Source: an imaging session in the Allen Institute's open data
# As a film repeats, activity shifts between two sets of inhibitory cells in visual cortex

For 27 minutes a mouse watched the same 81-second film over and over. The average activity of 391 inhibitory neurons in its primary visual cortex did not change. Beneath that flat average, about a tenth of the cells steadily faded, all of them within 200 µm of the surface. A similar number, mostly deeper, steadily grew more active. When a different film finally appeared, both groups returned to about where they had started, before the mouse began to run.

This mouse also hardly ran. It sat and twitched, which exposed something that running would have hidden: twitches that rocked the wheel by a few millimetres came with a pulse of activity in seven to nine of every ten inhibitory cells.

## The circuit and the experiment

Cortical inhibition is divided among several families of cells. Parvalbumin cells inhibit the cell bodies of excitatory neurons, and somatostatin cells inhibit their dendrites. VIP cells mainly inhibit other inhibitory cells. Layer 1, roughly the top 100 µm, has its own inhibitory cells, many marked by the gene NDNF, which sit among feedback axons from other areas. Because these families inhibit one another, the circuit can change where inhibition lands without much changing its total.

Here the calcium indicator jGCaMP8s was expressed in inhibitory cells of all families, so any family name given to a recorded cell is a guess. Eight planes, each 400 µm across and from 40 to 320 µm deep, were imaged about eleven times a second in a six-month-old female. Cells that seemed to appear in two planes were counted once.

The mouse was head-fixed on a wheel, with no task or reward. It saw 28 different clips for 26 minutes, then 20 showings of one film (the loop), then 27 further clips for 24 minutes. I call the clips new because each was played once that day. The logged film times appear to run two seconds early. With that allowed for, the tissue responded about 0.15 s after a change of clip in all three parts of the session.

Activity is given in SD, the standard deviation of each cell's own signal over the session. The pictures themselves and the pupil were not available.

## 1. One group of cells fades as the film repeats, and another grows

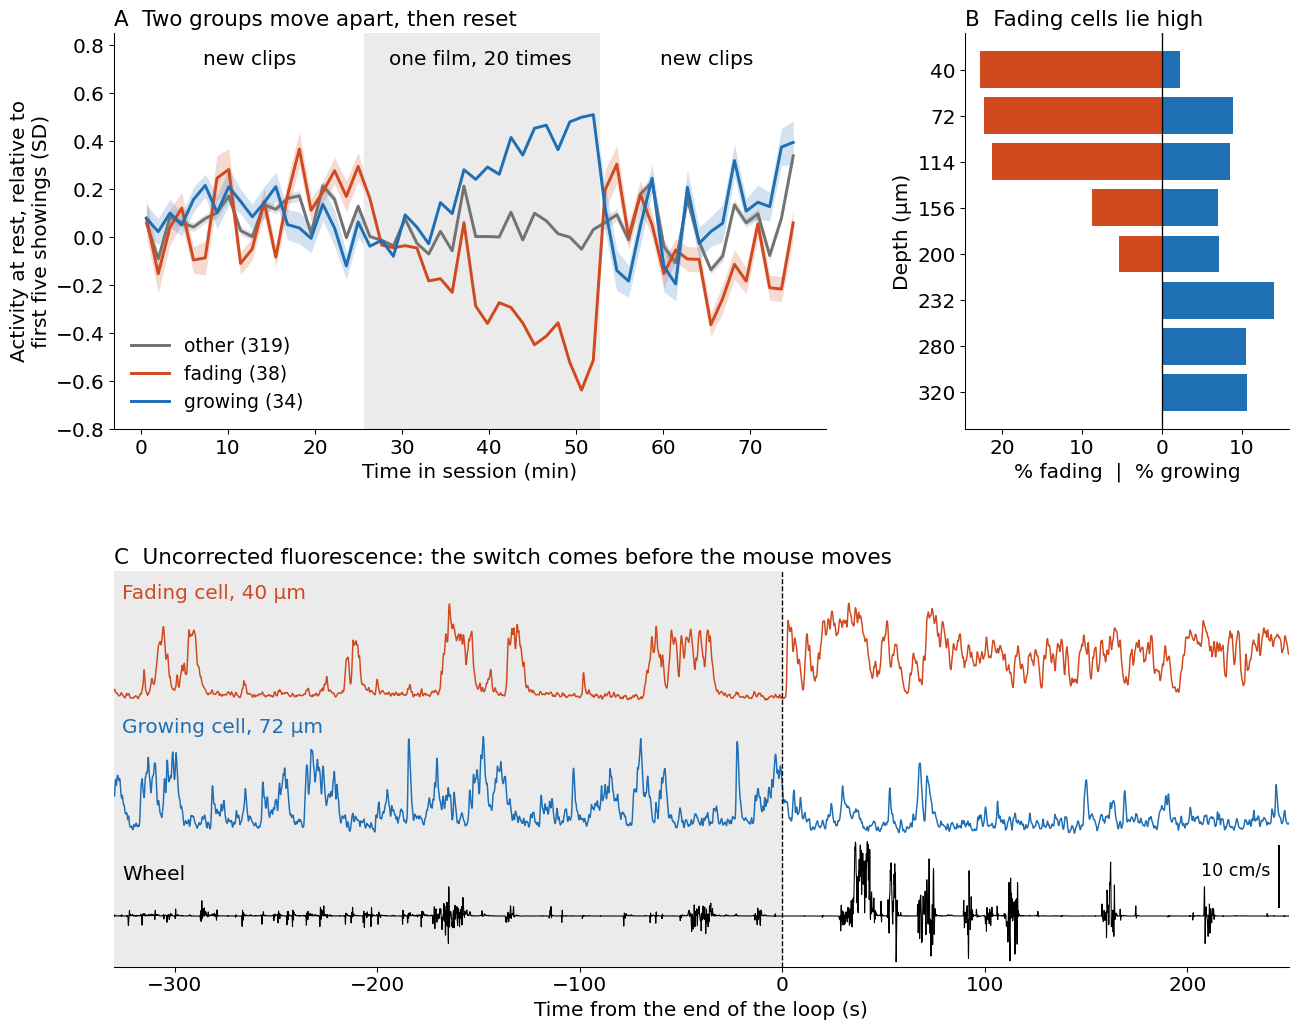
While the mouse sat still, 38 cells declined significantly across the 20 showings and 34 increased (panel A). Shuffling the order of the showings almost never produced more than two such cells. From the first five showings to the last five, the fading cells lost 0.49 SD and the growing cells gained 0.47 SD. In terms of firing estimated from calcium, the typical fading cell fell to 45% of its early level and the typical growing cell rose to 176%. The mean of all cells moved by about 0.01 SD or less.

The change accumulated through most of the loop. It was a consistent property of each cell: trends measured on odd showings predicted trends on even ones, with a correlation of 0.69. The two groups are best seen as the ends of a continuum, so their counts are approximate.

Depth mattered (panel B). Fading cells made up 22% of the cells between 40 and 114 µm, but none of the 142 cells at 232 µm and below. Growing cells occurred at every depth, and half of them were in those three deepest planes. Their median depth was 216 µm, against 72 µm for fading cells. The gradient held among cells of similar signal quality.

The fading cells also behaved as a team outside the loop. During new clips, with the mouse still, their pairwise correlation averaged about 0.3, twice that of random cells from the same depths. Growing cells were far less alike (about 0.1) and may be a mixture of types.

Some of the fading is probably slow drift in the recording, because the uncorrected brightness of these cells was already falling before the loop. Removing each cell's session-long trend left a fall of 0.31 SD in the fading group and a rise of 0.40 SD in the growing group. The number of fading cells ranged from about 25 with that treatment to about 125 with no allowance for drift, when some deep cells faded too. Fading was always commonest near the surface.

Other work suggests who these cells might be. Over days of exposure to a grating, somatostatin cells in layer 4 of visual cortex become more active while parvalbumin cells disengage (Hayden and colleagues, 2021). VIP cells are driven by novel images and suppressed by familiar ones (Garrett and colleagues, 2020). In auditory cortex, layer 1 NDNF cells respond less after repeated sounds that predict nothing, and somatostatin cells inhibit them (Abs and colleagues, 2018). My guess is that the fading cells are NDNF and VIP cells, and that the growing cells include somatostatin cells that suppress them. If so, a shift usually studied across days is under way within half an hour.

The two groups did behave like rivals. During new clips their averages were uncorrelated (0.04), whereas random groups of the same sizes and depths correlated at 0.74. Once the rise and fall shared by all cells was set aside, they moved in opposite directions from moment to moment (−0.72, against −0.12 for random groups). Direct suppression could produce this, but so could different inputs.

## 2. The shift reverses when the film changes

The strongest evidence that the shift is biological is its reversal, which played no part in choosing the cells. In the seven minutes after the loop, 37 of the 38 fading cells rose, and the group gained 0.63 SD. Of the 34 growing cells, 28 fell, and the group lost 0.45 SD. Cells picked for their trends at other times in the session also tended to rebound, but by at most about half as much. The reversal was also present in uncorrected fluorescence, whereas the tissue around both groups brightened slightly. Bleaching or a steady drift of focus would not reverse in this way.

One striking layer 1 cell (panel C) was active for 64% of the still time in the first five showings and 17% in the last five. After the loop it was active for 88%.

The reversal took less than half a minute. The fading group jumped about two seconds into the new clip, sank back to its late-loop level between 8 and 17 seconds, and then climbed again. Apart from stirrings of under a millimetre, the mouse stayed still for 28 seconds. Over that window the fading cells were already 0.61 SD above their average in the last five showings, and the growing cells were 0.39 SD below theirs. Only at 35 seconds did the mouse break into its first real run of the day.

Fidgeting did not reset the circuit. Nine long bouts of movement later in the loop excited both groups, but afterwards the gap between them was as wide as before. Those bouts only rocked the wheel, however, while three quarters of the session's running fell in the seven minutes after the loop.

Such a quick recovery argues against fatigue of the fading cells. They seem to have been held down, or deprived of an input, late in the loop. That could reflect a memory of this particular film. It could equally reflect a mouse losing interest and then being roused, and without the pupil the two cannot be separated. One result favours a part for general state: by the end of the session about 40% of the reset had worn off, although the clips were still new.

What the new clips showed may also have mattered. Before the loop, the gap between the groups ranged over about 1 SD from clip to clip, as much as the whole loop moved it. The switch happened only once, and the looped film was never shown again.

## 3. The shift changes how much cells fire, not when

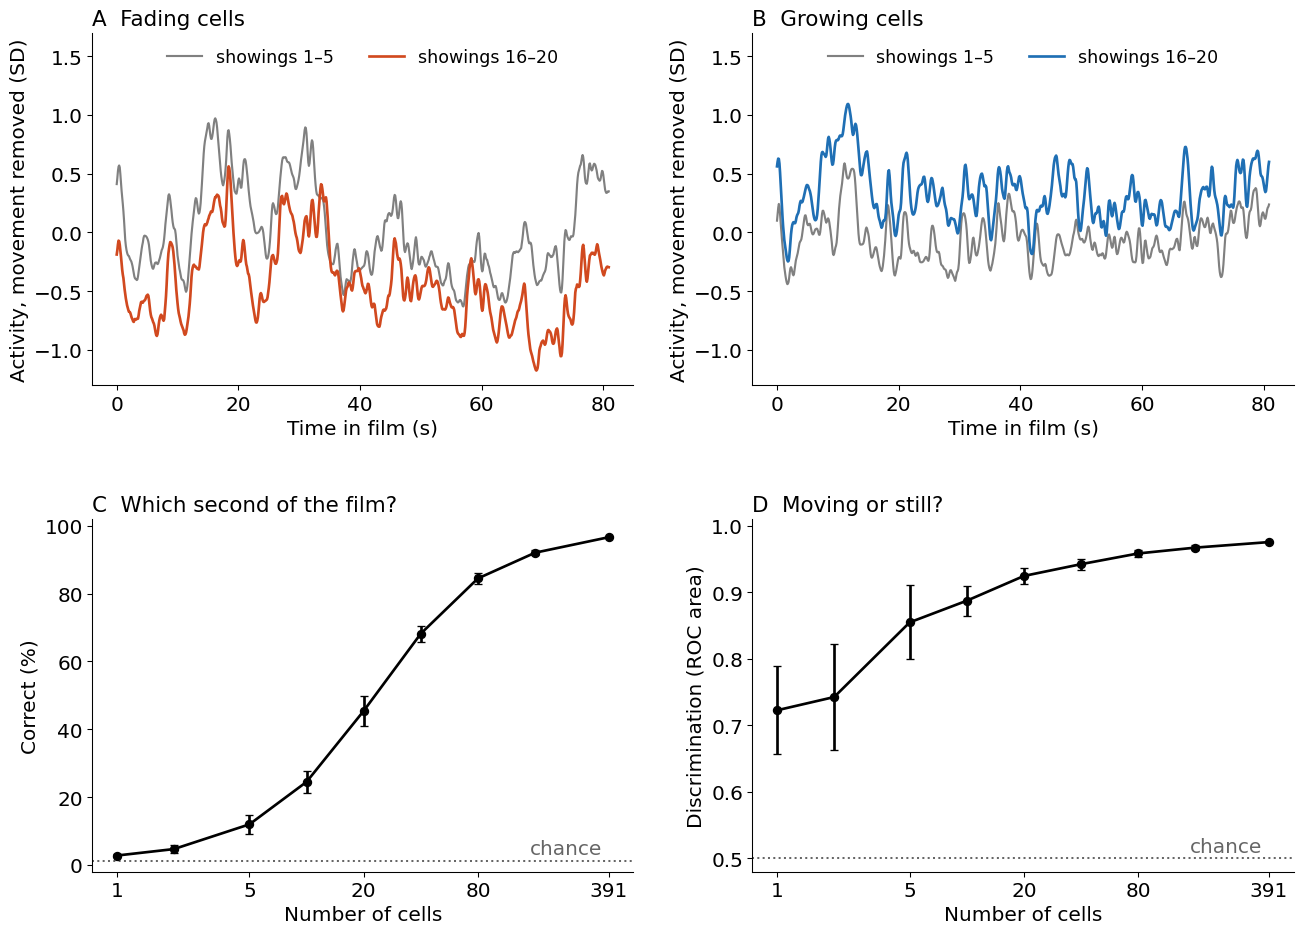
The shift did not single out particular scenes. With the effects of movement removed, the fading group was lower late in the loop at 98% of the film's moments, and the growing group was higher at all of them (panels A and B). The growing cells gained 0.50 SD at their preferred moments and 0.29 SD at their least preferred, so the change combined a general lift with some amplification.

Each cell largely kept its pattern of peaks and troughs. Early and late responses of fading cells correlated at 0.77, against 0.78 for two sets of showings that each mixed early and late. Growing cells gave 0.74 and 0.73. A readout of the whole population, trained on the first five showings, identified the current second of the film 89% of the time in the next five and 92% in the last five.

There was no comparable adaptation over seconds. A change of clip produced only a small, brief rise of 0.08 SD. After that, population activity 15 to 35 seconds into a clip was the same as at 2 to 8 seconds (a difference of −0.01 ± 0.03 SD). Natural films keep changing, which may prevent ordinary adaptation from building up. The likeliest arrangement is a stable visual drive with a slow, separate influence that sets each cell's level.

## 4. Single cells follow the film, while their average follows the body

All 391 cells responded to the film more repeatably than chance. The median correlation between two showings was 0.29, where time-shifted showings rarely exceeded 0.04. It was still 0.29 after the signal of the surrounding tissue was removed.

In the typical cell, the film predicted 22% of the variance on held-out showings, and the wheel predicted about 10%. In the average of all cells the order reversed: the film predicted 16% and the wheel 48%. Cells prefer different moments of the film, so their visual responses partly cancel. Movement pushes most of them the same way, so its effects add.

The two signals therefore need different numbers of cells to be read (panels C and D). Asked which of the 81 seconds was on the screen, where chance is 1.2%, 20 random cells were right 45% of the time. Forty cells reached 68% and the whole population 97%. The population average alone managed 3%. Movement cost some accuracy: 40 cells scored 59% while the mouse moved and 70% while it was still. Layer 1 was as informative as the deepest planes, with 69% and 68% from 40 cells.

Movement, a simpler two-way question, could be read from very few cells. On a scale where 0.5 is chance and 1 is perfect, one cell separated moving from still seconds with a score of 0.72, and ten cells reached 0.89.

Inhibitory cells are often described as pooling the activity of their neighbours. These cells were much more varied than a single pool would allow: eleven independent time courses were needed to capture 80% of their repeatable film response. Each probably samples a different set of excitatory inputs. The surrounding mesh of inhibitory axons and dendrites also identified the second well (92%), though its signal includes blurred light from cell bodies.

## 5. Tiny twitches recruit most inhibitory cells

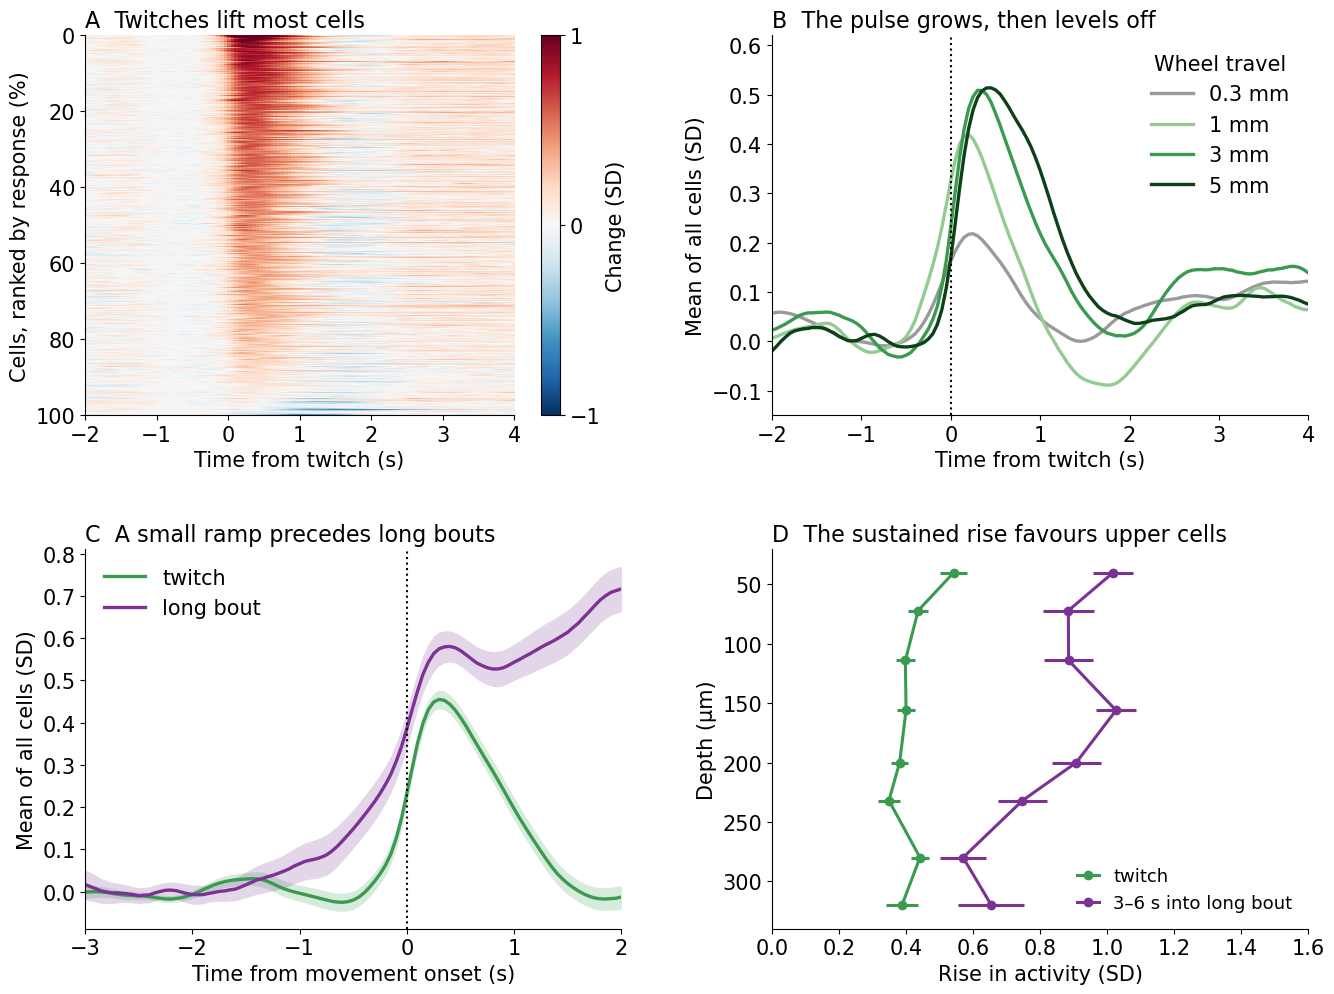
The mouse exceeded 5 cm/s for only 29 seconds in the whole session, but it moved the wheel about 400 separate times. Of these, about 150 were twitches that lasted under a second and followed at least four seconds of quiet. The typical twitch took 0.4 seconds and rocked the wheel back and forth through a total of 2.7 mm.

Averaged over these twitches, 353 cells (90%) became significantly more active and only two became less so (panel A). The mean rise was 0.45 SD, about five times the response to a change of clip. It reached half height within 0.1 seconds of the first wheel motion, peaked at about a third of a second, and had halved again by one second. At every depth, 81 to 95% of cells took part.

Some of that signal may belong to the surrounding tissue, which brightened too. The brightest quarter of cells rose twice as much as their surroundings, but cells in the three deepest planes rose only about a tenth more. With the surrounding signal subtracted in full, 73% of cells still rose and 4% fell.

The pulse grew with the movement but soon levelled off (panel B). Still fainter stirrings of about 0.3 mm gave a peak of 0.22 SD, twitches of 1 mm gave 0.42 SD, and twitches of 3 to 5 mm gave about 0.5 SD. Larger twitches also gave longer pulses. Forward and backward twitches recruited much the same cells. Fading and growing cells responded about equally, and repetition had little effect on either group's pulse.

Movement of the brain under the microscope is an unlikely cause, since it should dim some cells as it brightens others. Nor did the film explain the pulse. Some scenes did seem to provoke movement, as the starts of movements in different showings coincided 17% more often than chance. But twitches during the loop came with a rise of about 0.5 SD, while the same film moments in other showings gave 0.01 SD.

Excitatory cells behave differently. In a large survey of fidgets in mouse visual cortex, about 26% of excitatory cells were activated and 21% were depressed (Ramadan and colleagues, 2022). The methods differ, but so widespread a pulse of inhibition would be a natural source of that depression. Its early ceiling suggests a signal that says more about when a movement occurs than about its size, carried perhaps by acetylcholine or by motor-related axons. An eye movement accompanying each twitch could also contribute, by sweeping the image across the retina.

## 6. Long movements begin with a small ramp, and twitches do not

Twitches came with almost no warning from these cells. The 42 bouts that followed quiet and lasted four seconds or more were different: on average, the population began to climb about a second before the wheel moved (panel C). Between 1 and 0.2 seconds before onset, activity had risen 0.12 SD ahead of long bouts and not at all ahead of twitches (p = 0.008). The wheel was equally quiet before both.

The forecast was weak. On the same scale as above, the rise distinguished a coming long bout from a coming twitch with a score of 0.63. It scored only 0.55 in the last third of the session. Part of the ramp may be visual: for the ten such bouts in the loop, about half of it also appeared at the same film moments when the mouse was still. Movements of the face or body that did not turn the wheel may also have started earlier.

Once a long bout was under way, a second and slower response developed, and it favoured the upper cells (panel D). Three to six seconds in, cells down to 200 µm had risen 0.94 SD and deeper cells 0.66 SD. The gap narrowed to 0.98 against 0.81 among cells of similar signal quality. The twitch pulse, by contrast, was similar in the two groups, at 0.43 and 0.39 SD.

Noradrenaline and acetylcholine axons in cortex are known to become active before walking, and the acetylcholine signal persists throughout it (Reimer and colleagues, 2016). Inhibitory types with more axon in layer 1 are also the ones most active during arousal (Bugeon and colleagues, 2022). A plausible reading is that a rise in arousal, perhaps prompted by a scene, comes first, lifts the inhibitory cells, and makes a long bout more likely.

## What this session suggests

In this one mouse, the same inhibitory cells carried three signals. The film set a detailed and stable pattern across cells. Movements added a brief pulse to most of them. As one film repeated, activity slowly moved away from a correlated superficial group and towards a scattered, deeper one, and it moved back when the film changed.

The third signal was invisible in the average of all the cells. If it reflects familiarity rather than waning arousal, and if the guessed identities are right, familiar scenes hand control of excitatory dendrites from layer 1 cells to somatostatin cells. Identifying the cells by their genes, tracking the pupil, and showing the looped film once more after the reset would test that idea.

